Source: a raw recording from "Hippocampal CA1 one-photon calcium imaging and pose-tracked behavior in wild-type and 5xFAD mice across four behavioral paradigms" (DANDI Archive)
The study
The collection was made to ask how CA1 cells represent place, movement, objects and context across days, genotypes (wild type, 5xFAD) and treatments (saline, the NMDA-receptor blocker MK-801), in open fields and a contextual fear task.

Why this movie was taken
It is one routine recording of many, not chosen for its content. Wild-type male F37, 13 months, freely explores a round 98 cm arena on day 3 of 3, one day after saline (control); no injection today. Dorsal CA1 is imaged through a GRIN lens with a head-mounted miniscope; GCaMP6s (AAV, CAG promoter) brightens as calcium rises. Left: fluorescence, fixed contrast. Right: local dF/F above each pixel's 30th percentile, diffuse background removed, black 0 to white +42.1%; field-wide changes show only on the left. 178 frames, 0-59.43 s, about 0.34 s apart, starting 311 s into the session; each averages 10 motion-corrected frames, so fast events blur. Lossy compression leaves blocky texture. Pixels 2.53 µm. Speed is mostly 1-3 cm/s, faster at 18-22 s (5-10) and 32-34 s (5). Many bouts are auto-scored as rearing, the longest 21.6-32.6 and 43.1-50.0 s. The mouse is mostly in the middle zone, by the wall 28.9-30.9 and 31.5-32.3 s.

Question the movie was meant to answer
Where and when does CA1 fluorescence change during the minute, and does any change coincide with movement, scored rearing or position?

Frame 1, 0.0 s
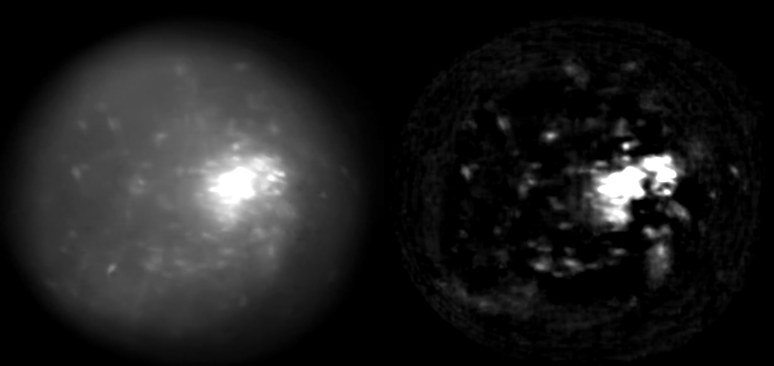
Dorsal CA1 holds a dense sheet of pyramidal cells, driven by CA3 and entorhinal input and restrained by local interneurons. In other work, many of these pyramidal cells act as place cells: they fire in bursts when the animal occupies a particular location, and cells with different fields are largely intermingled, so normal activity looks scattered. Spiking opens voltage-gated calcium channels, and GCaMP6s reports the calcium rise with a decay lasting around a second or more. The CAG promoter is not neuron-specific, so interneurons or glia could also contribute. The recording asks whether this activity follows movement, rearing or position in an untreated, freely exploring wild-type mouse.

As the movie opens, calcium is already strongly raised in one compact neighbourhood off the centre of the field. Its signal exceeds the +42% ceiling and merges many cells and probably their neuropil, with a neighbouring group showing separate, soma-sized spots. Elsewhere, scattered cells are only modestly active. Because dF/F is measured against each pixel's own low level, dense expression alone cannot explain the patch. Such clustering is unusual for place coding. Local co-activation, or a calcium microwave of the kind reported after viral GCaMP expression in hippocampus, is possible; one frame cannot show whether it spreads.

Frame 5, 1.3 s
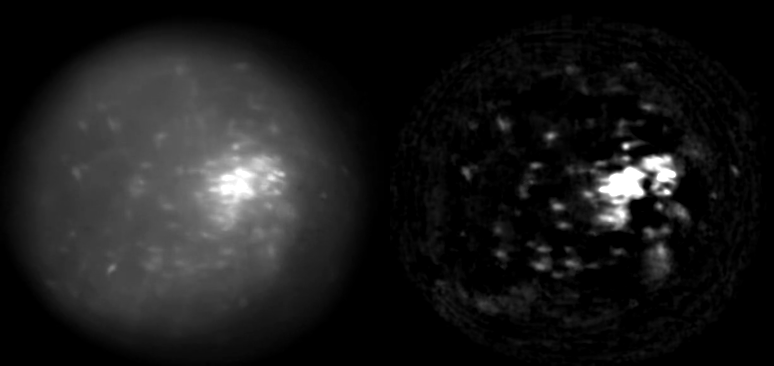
The active neighbourhood is winding down where it stands: calcium falls steadily over 1.3 s, and no front moves into adjoining tissue. The diffuse signal on the patch's flank fades most clearly, leaving separate soma-sized spots where cells had been merged. That haze is probably neuropil plus out-of-focus cells whose calcium is being pumped out and buffered, with the slow unbinding of GCaMP6s stretching the decline. The raw fluorescence also drops, so this is a real local decrease, although the core still exceeds the dF/F ceiling, which hides its decay there.

Meanwhile a few individual cells outside the core, including one well beyond it and one in the dark gap beside it, brighten modestly by about 0.7 s and stay up, as independent firing would produce. The movie therefore probably opened late in a local event. A wave that had already passed remains possible, but nothing here shows travel. The mouse is mostly slow in this recording, and no listed fast run or long rear coincides with this decline.

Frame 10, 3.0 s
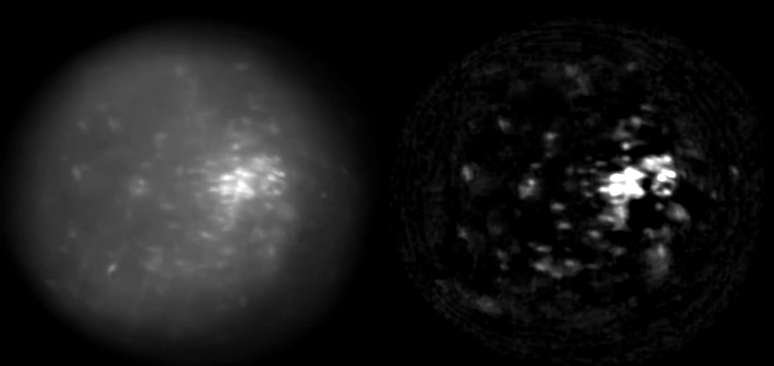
The active neighbourhood keeps clearing calcium in place, three seconds into the movie. Its saturated core shrinks and splits toward individual cell bodies, its lower flank thins further, and raw fluorescence dims with it. Such a slow decline, with the core still above the dF/F ceiling, probably reflects a very large calcium load or continued firing in some cells as well as slow GCaMP6s unbinding.

As the patch fades, a small group of cells well across the field gains calcium, building gradually from about 2 s to 3 s in both the raw signal and dF/F. Quieter tissue separates it from the patch and no front crosses between them, so separate recruitment of cells fits better than a spreading wave. A few cells just above the patch also brighten near 2.7 s, while others nearby hold or fade, as in asynchronous pyramidal firing. The mouse is slow, and two brief scored rears fall here (1.6-2.2 and 2.6-3.3 s). The group's climb spans both and the pause between them, so neither can be named as its trigger.

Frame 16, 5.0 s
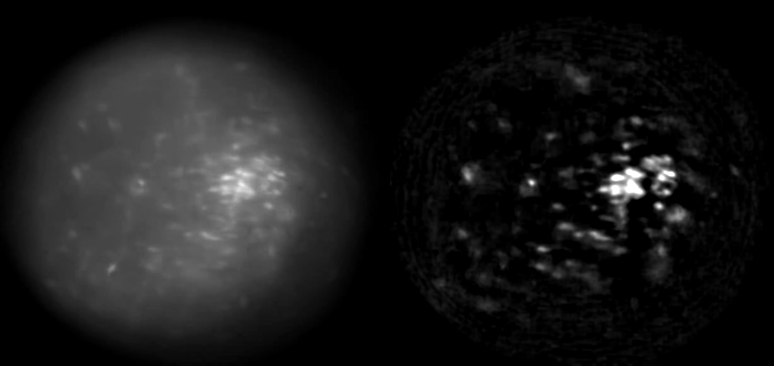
Calcium keeps draining from the active neighbourhood while individual cells around it switch on at different times, so the network is shifting from one clustered event towards scattered firing. The core shrinks further in both raw fluorescence and dF/F, and separate somata emerge, although several still exceed the ceiling.

Just below the patch, a small elongated group gains calcium by 3.4 s and peaks near 3.7 s. Its diffuse surround then fades, leaving a narrower bright source, while one or two neighbours on its far side brighten by 4.7-5.0 s. This is too local and patchy to call a travelling wave. A single cell beside the patch rises more slowly, from about 3.4 s to 4.4 s, and stays up, probably through repeated spiking.

Across the field, the group that rose earlier resolves into one persistently bright soma as its halo dims; a cell beyond it strengthens too. Meanwhile, other cells lower in the field fade. A scored rear fills most of this interval (from 3.7 s), but the elongated group was already bright at 3.4 s and cells change in opposite directions during it, so one shared rearing signal does not explain the pattern.

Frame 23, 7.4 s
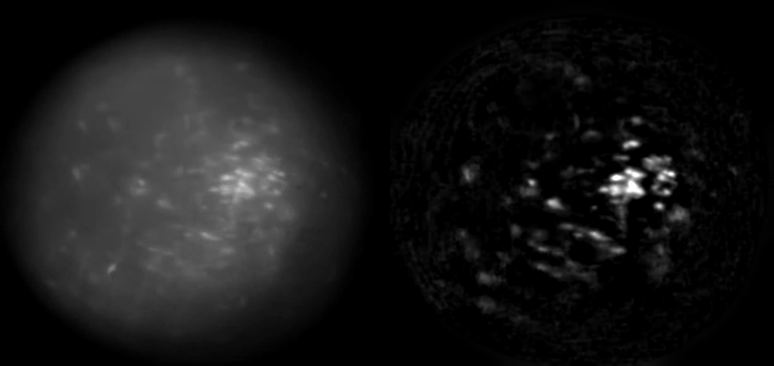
Individual cells are now taking over from the clustered event, each gaining calcium on its own schedule. A cell just above the patch brightens between 5.4 and 6.0 s and is still bright at 7.4 s. A second, in the gap between the patch and the isolated bright soma, climbs from about 5.4 s to 6.7 s and also holds. Both rises show in raw fluorescence, and plateaus of a second or more probably mean repeated spiking prolonged by slow GCaMP6s unbinding. Below the patch, a cell at the near end of the elongated group brightens around 6 s, then weakens slightly.

Meanwhile the core loses calcium only slowly, with several somata still above the dF/F ceiling. The isolated soma, the group beyond it and the diffuse patch near the upper edge all fade. Raw fluorescence over the whole field also drops by about a tenth, so background neuropil and out-of-focus activity are probably falling as well. The rising cells are separated by quieter tissue and no front links them, so asynchronous firing still fits best. Two short scored rears fall here (5.7-6.6 and 6.9-7.5 s), yet cells rise and fall within them, and whether these are place cells cannot be told.

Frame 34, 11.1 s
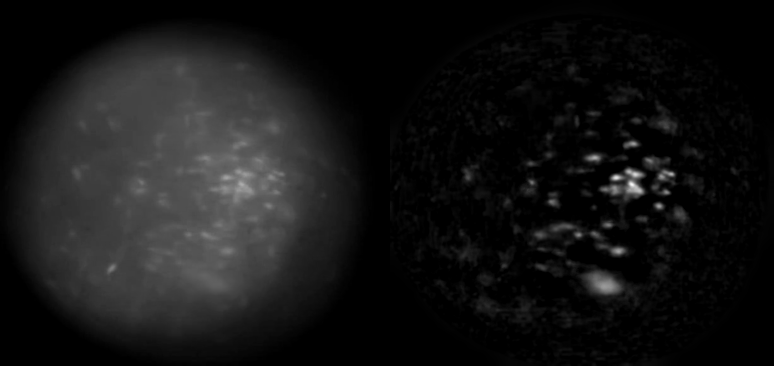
A new local calcium event is starting below the elongated group, in tissue that had been quiet. It appears faintly at about 9.4 s, builds slowly to 10.4 s, then climbs sharply by 11.1 s, also in raw fluorescence. It is smooth, about 77 by 43 µm at half its height, far wider than one soma, and shows no separate cell bodies. It could be neuropil with several co-active cells, out-of-focus neurons, an astrocyte response (CAG does not exclude glia), or the start of a microwave like the one suspected at the opening. So far it grows in place, separated from the fading patch by dimmer tissue.

Meanwhile single cells keep taking turns: one beside the patch switches on between 8.7 and 9.4 s, then slowly fades, and one at the patch end of the elongated group brightens by 9.4 s and holds. The gap cell declines and the old core keeps draining. The sharp climb comes during a scored rear that began at 9.7 s, but the event was already faintly visible before it, and most neighbouring tissue does not join in, so rearing is at most one possible contributor.

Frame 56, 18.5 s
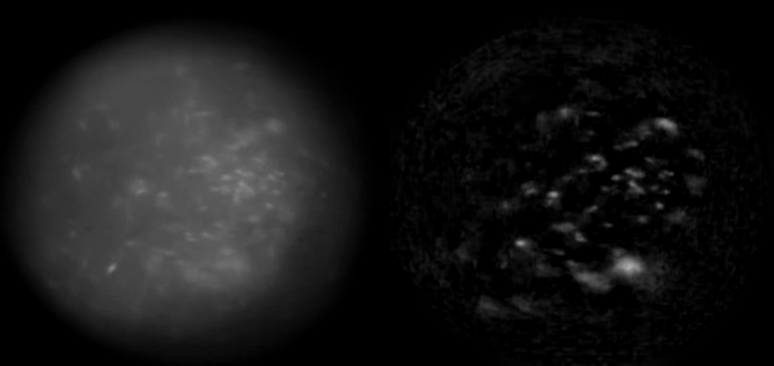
CA1 shifts from one slow, stationary calcium event to a broader rise that begins before the listed run at 18 s. The smooth event below the elongated group peaks near 12.4-12.8 s, then fades over about 5 s without spreading. That weakens the microwave idea; such slow decay fits sustained co-activity or an astrocyte response, though neither is proven. By 18.5 s a second diffuse source has risen beside it, nearer the old core, suggesting recruitment of neighbouring tissue.

Meanwhile the old core keeps losing calcium, while a compact source near the upper edge builds by 12.4 s, peaks near 16.8 s and stays raised.

From about 16.5 s, cells at the far end of the elongated group and diffuse patches above and below brighten, late in a scored rear (15.6-17.3 s). The raw fluorescence of the whole field also climbs, from its low near 14.4 s to about 8% higher by 18.5 s, even far from any local source. In-focus detail does not sharpen or brighten with it, so added diffuse signal, probably neuropil and out-of-focus calcium, fits better than a lamp change. It starts as the mouse begins to speed up, when arousal or movement-related input could be growing; blood-volume changes remain possible.

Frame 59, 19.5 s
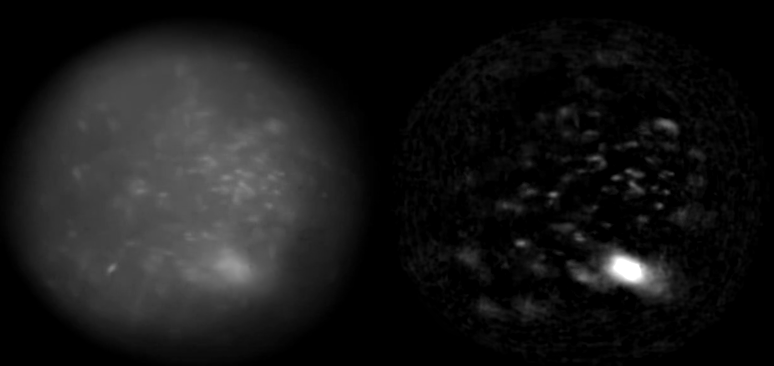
CA1 now shows two changes at once: the second diffuse source below the old core surges, while the whole field keeps brightening. The source's calcium climbs through 18.8 s and passes the dF/F ceiling by 19.1-19.5 s, and the saturated area grows by 19.5 s as raw fluorescence rises too. The peak stays nearly fixed and the halo extends mainly away from the earlier smooth event, whose own tissue stays dim. This is growth in place, with scattered light possibly widening the halo, rather than a front travelling through CA1.

The smooth source, several somata wide, probably reflects synchronous firing of neighbouring or out-of-focus neurons and their neuropil. A microwave at its onset or an astrocyte response also remains possible.

The surge falls within the 18-22 s run and a scored rear from 18.7 s, but the source had appeared by about 18.1 s, before that rear. Raw fluorescence across the field gains another 4% in this second, as if diffuse activity were following the run, even though the diffuse patch near the upper edge and several single cells weaken in the local signal. Running may therefore raise a shared background without driving every cell.

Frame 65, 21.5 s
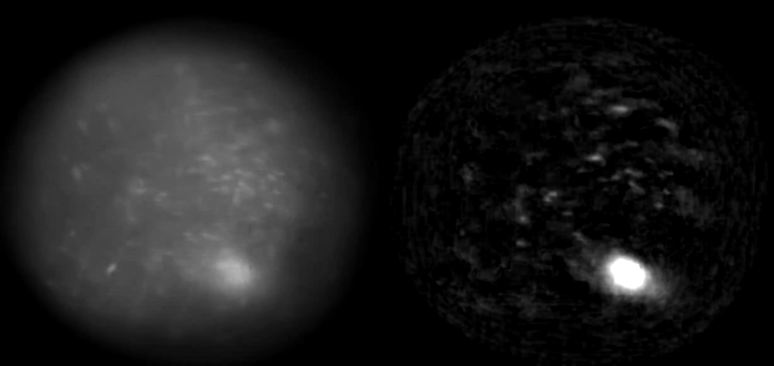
The second diffuse source is moving from surge to plateau: its calcium gains little after about 20.5 s, while raw fluorescence stays high. Calcium entry is probably now roughly matched by clearance, or slow GCaMP6s unbinding is holding the signal up; the dF/F ceiling hides the true peak. The saturated area still extends slightly on one side, towards the lens edge, where tissue begins to brighten from about 21.1 s, while the flank toward the earlier smooth event does not gain. This one-sided growth is a first hint of spread, though scattered light could exaggerate it, and it does not separate neurons from astrocytes.

Elsewhere, one cell at the edge of the old core brightens by about 20 s, holds, then weakens slightly, while most other core cells and the lower patches dim. Diffuse signal also builds near the upper edge, but streaking there at 21.5 s suggests residual brain motion contributes.

The whole field's raw fluorescence climbs to about 18% above its low before the run. Single cells change in both directions, so this shared rise is probably neuropil and out-of-focus activity, or partly blood volume, that follows running. The long scored rear has not yet begun and cannot explain either change.

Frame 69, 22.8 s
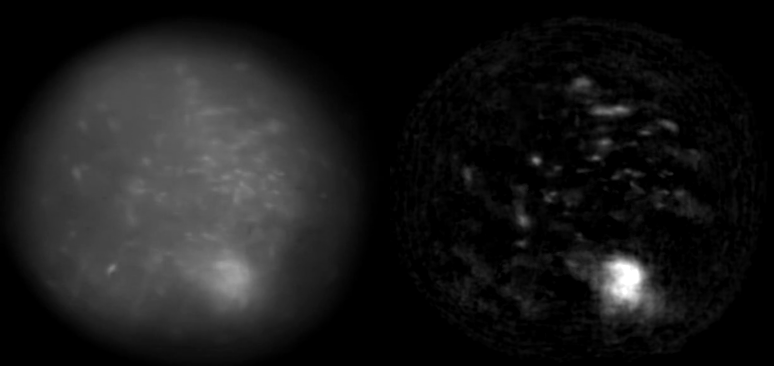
The second diffuse source is now leaving its plateau and recruiting tissue on one side. From 21.8 s its saturated core shrinks as calcium there begins to fall. The tissue on its flank facing the lens edge, away from the old core, had begun to gain calcium at about 21.1-21.5 s; it climbs steeply from 22.2 s and by 22.8 s forms a second bright lobe. Nearby somata stay put, so a sideways brain shift cannot explain this. Decline at the origin with a rise next door is clear evidence of handover. A slow wave, sequential firing of neighbouring groups or a spreading astrocyte response would look similar.

Elsewhere, a single well-isolated cell switches on from 22.2 s and strengthens to 22.8 s, while a soma in a separate group and sources near the upper edge also brighten.

The extension began while the mouse was still running and just before the long scored rear (21.6 s), so that rear did not start it. The field-wide brightening stops climbing here and holds, as the run ends.

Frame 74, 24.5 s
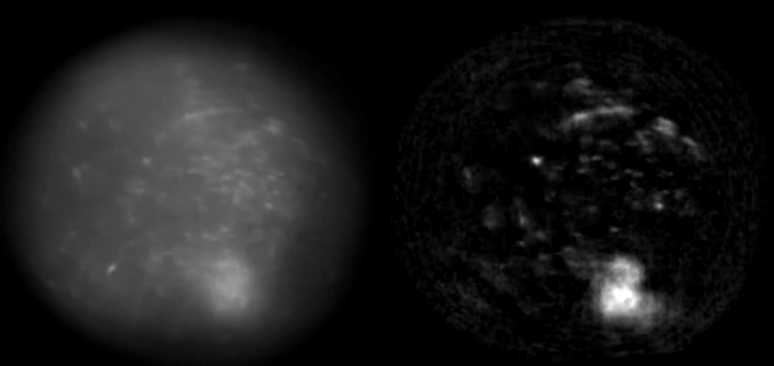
The second diffuse source is handing its activity to neighbouring tissue: calcium falls in the original lobe while the lobe nearer the lens edge gains it. The two are about equally bright near 23.5 s, and by 24.5 s the newer lobe dominates, with weaker signal spreading along its outer flank. The isolated soma keeps its place, so this is not a sideways brain shift. Tissue progressively nearer the lens edge had brightened in sequence from about 20 s to 22.8 s, advancing at very roughly 20-35 µm/s, although scattered light blurs this estimate. CA1 microwaves reported after viral GCaMP expression move at 5-25 µm/s (PMC11265795), so a slow local wave is plausible. Delayed firing of a second neuronal group, or spread through astrocytes, could still produce the same pattern.

The isolated cell climbs until about 24.2 s and holds, and a second soma switches on by 23.8 s, while a cell in the separate group fades. A cluster near the upper edge also brightens; the arc beside it lengthens and changes shape, so a tissue or focus shift may contribute there. These opposing changes occur within one continuing scored rear, giving no uniform rearing response.

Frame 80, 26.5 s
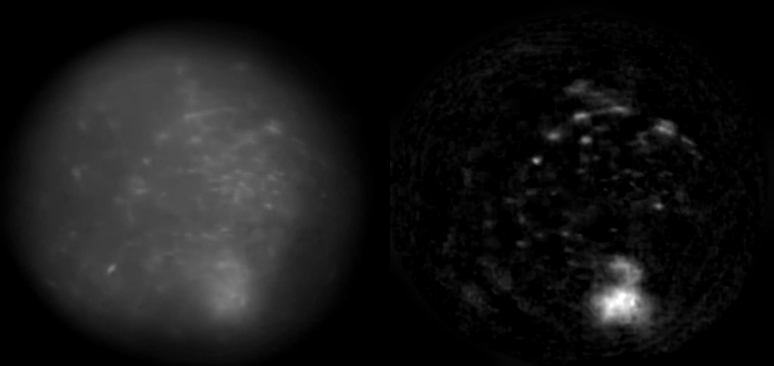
The handover is nearly complete: the original lobe keeps losing calcium while the newer one holds a plateau. In the original lobe the middle empties before the far rim, leaving a hook-shaped band. The newer lobe stays near its peak from about 25.2 to 26.2 s and only starts to dip at 26.5 s, with its outer flank fading first; its peak no longer advances while the isolated soma stays fixed. Clearing from the inside out fits a wave that has passed, with the earliest-active tissue recovering first, but separate neuronal groups or astrocyte domains decaying at different rates could look the same.

Raw fluorescence also falls by about a tenth over the whole field, which accounts for the dimming over the newer lobe. This shared background drops a few seconds after the run ended and while the scored rear continues, so it follows speed better than rearing.

Elsewhere, two cells between the isolated soma and the upper arc switch on in turn: one by 25.2 s, the other between 25.5 and 25.9 s. Both stay up, probably through repeated spiking. The isolated soma declines, as do the faint diffuse patches away from the event. The upper arc weakens and breaks into spots, so some of its earlier signal may have been a focus shift.

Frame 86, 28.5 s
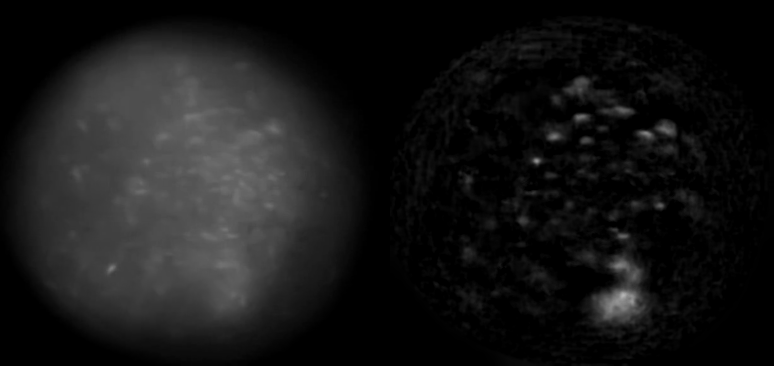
The slow calcium event is now decaying in both lobes without recruiting more visible tissue. The newer lobe drops from the dF/F ceiling to well below it by 28.5 s, dimming in raw fluorescence too, while its centre barely moves. The hook left by the original lobe also weakens and breaks up. The spread therefore looks like one local step that stopped, although the newer lobe lies near the dim lens edge and activity could have continued out of view. Shared decay over about 2 s suggests that the drive has ended and that calcium clearance and slow GCaMP6s unbinding now dominate. This does not distinguish a short-lived microwave from sequential neuronal groups or astrocytes.

Meanwhile, a soma-sized source between the hook and the old core switches on near 27.5 s, then fades slightly; another, farther across the field, rises by 27.2 s and weakens. A source beside the bright upper cluster builds from 27.9 s, though the arc's simultaneous loss suggests a focus shift may contribute. The same rear continues and the wall visit has not begun, so neither boundary explains the decay.

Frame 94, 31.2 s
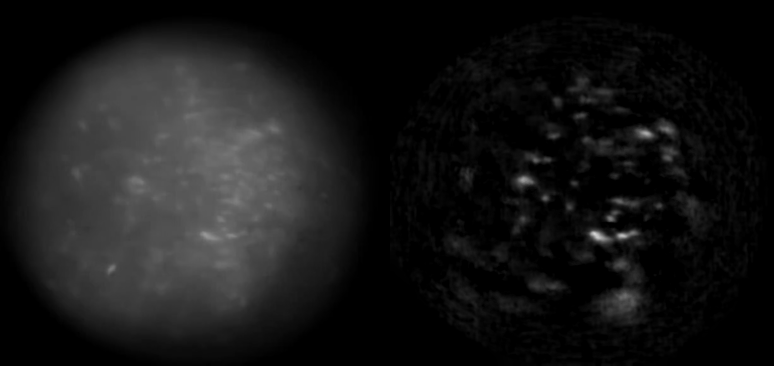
CA1 is returning to separate cell activity as the slow event drains away: both lobes keep losing calcium in place, and the hook thins to a remnant, with no further spread in view.

Between the hook and the old core, two neighbouring sources take over. The one that had faded after 27.5 s strengthens again by 29.5 s, when a partner appears beside it; the partner climbs until 31.2 s and becomes the brighter. Both brighten in raw fluorescence, probably through repeated spiking in adjacent cells, their elongated outlines perhaps including processes. Across the field, another cell rises from 29.5 s to 31.2 s, while one near the upper edge peaks around 30.2-30.9 s. Raw fluorescence over the whole field also recovers by about 5% by 30.2 s, so diffuse activity is probably rising again although the mouse is still slow.

These rises begin around the time the mouse reaches the wall at 28.9 s, so some cells could have fields there. However, the partner and the distant cell stay bright after it leaves at 30.9 s, the same rear continues, and one visit cannot show position tuning. Faint streaky patches lower in the field may include residual motion.

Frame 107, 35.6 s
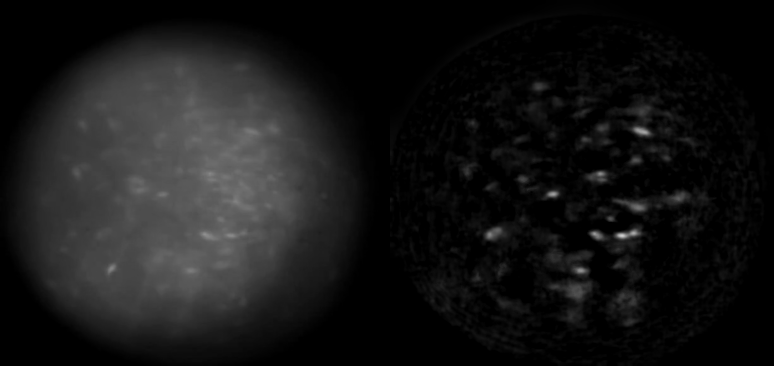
CA1 exchanges one set of active cells for another while the remnant of the slow event drains further. The adjacent pair separates in time: the partner that led at 31.2 s loses calcium from about 32.6 s, while its neighbour holds and is the brighter by 34.9 s, so these are probably independently firing cells. Above them, a compact source rises by 33.6 s, peaks near 34.2 s in raw fluorescence too, then declines. An elongated band between this source and the pair extends toward the lens edge by 34.2 s and stays. By 35.6 s three separated, soma-sized sources have switched on, and a fourth near the upper edge has recovered after fading.

The distant cell fades after 31.9 s. The compact source rises during the 32-34 s run. The late group appears after it, during a new scored rear from 34.0 s, with the mouse off the wall. Raw fluorescence over the whole field stays about 10% above its baseline through the run, then starts to fall by 35.6 s; it was already raised before the run. Opposite changes in single cells again argue against one drive shared by all of them; residual motion may shape the faint patches and the band.

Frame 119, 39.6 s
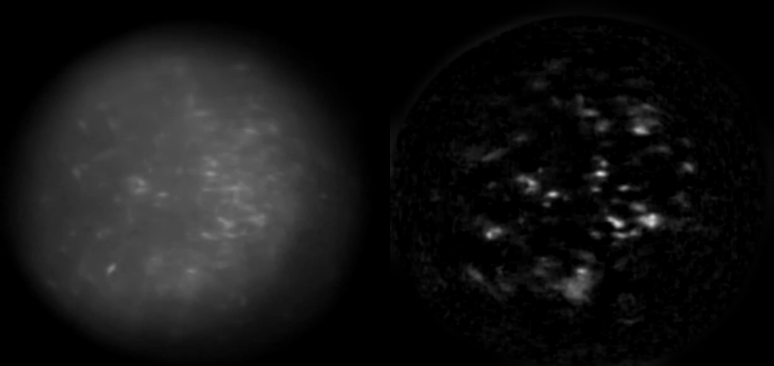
CA1 now recruits neighbouring cells one after another as the mouse stays slow and a scored rear ends (36.7 s). Beside the row of soma-sized sources already active, an adjoining cell gains calcium from about 36.3 s to 38.3 s. A broader source about 90 µm nearer the lens edge follows from 37.6 s and keeps growing to 39.6 s, in raw fluorescence too. The row itself fades only slightly, and distinct sources switch on in turn, so staggered firing fits better than a smooth front, though a small local wave is possible. Most of this recruitment follows the rear, while the field-wide raw fluorescence sinks back to baseline, so local firing and the shared background part company here.

A separate stack gains one cell by 37.6 s and another by 38.9 s, and a ring-like source, too wide for one pyramidal soma, strengthens sharply by 39.6 s. Below, a soma peaks near 36.3-36.9 s and then fades, while the diffuse patch beneath it stays bright. That patch is therefore not merely the soma's scattered light; neuropil, deeper cells or an astrocyte could supply it. The bright cell near the upper edge peaks near 37.6 s and declines, so the timing remains mixed.

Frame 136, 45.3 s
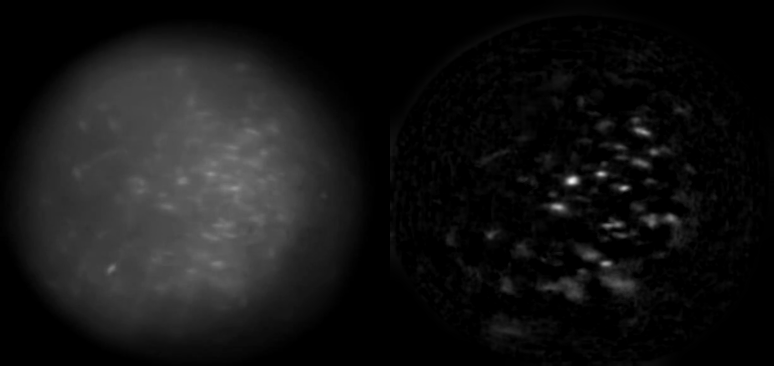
CA1 swaps one active set for another, and much of the turnover comes just after the long rear begins at 43.1 s. The earlier set decays first: the ring-like source and its small neighbour weaken from about 40.6 s and are nearly gone by 44.3 s. The broad source near the lens edge and the row beside it hold longer, then break into weaker spots.

One soma between the ring and the stack then gains calcium by 44.3 s and is among the brightest by 45.3 s, when a second switches on just below it. Both show in raw fluorescence, consistent with burst firing. Smaller sources on the lens-edge side appear from 43.3 s. The lower diffuse patch fades while another forms beside it, perhaps a small local handover.

Rearing-related input could recruit the new cells, but the fading began before the rear. Raw fluorescence also brightens broadly on that side by 45.3 s, so shared input, or a focus shift as the head tilts, could contribute to the faint sources.

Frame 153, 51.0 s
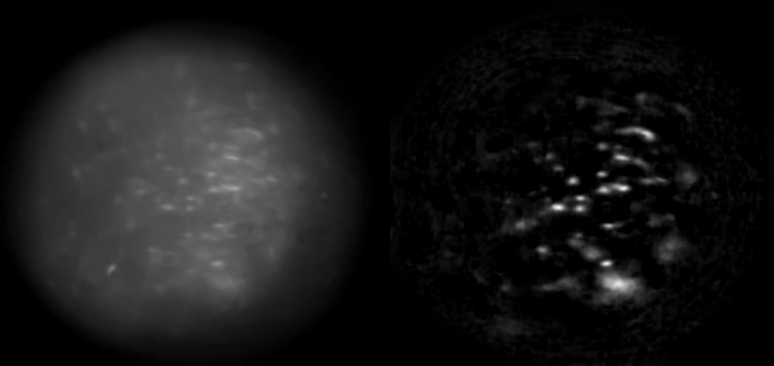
CA1 keeps a core set of cells active through most of the rear, then recruits new cells and diffuse tissue around its end at 50.0 s. The soma that led at 45.3 s stays strong until about 49 s and declines by 50.0 s, probably as its bursting stops. The soma below it weakens until 49 s but rebounds by 50.0 s, when two neighbours switch on beside it; all three remain bright at 51.0 s. Their near-synchrony suggests shared local input, though the first soma's opposite change argues against a uniform rearing signal.

The newer of the lower diffuse patches peaks near 46.3 s, loses about 40% of its rise by 49 s, then swells in place from 49.7 s to three times that level by 51.0 s, in raw fluorescence too. The swelling thus starts just before the rear ends and continues as another begins at 50.8 s, so it marks neither boundary cleanly. A fainter source nearer the lens edge joins it. Co-active neurons with their neuropil, astrocytes or an early microwave could each explain this; no front connects them. An upper arc builds more gradually from 48.3 s, but streaks beyond it at 51.0 s suggest that motion or focus contributes there.

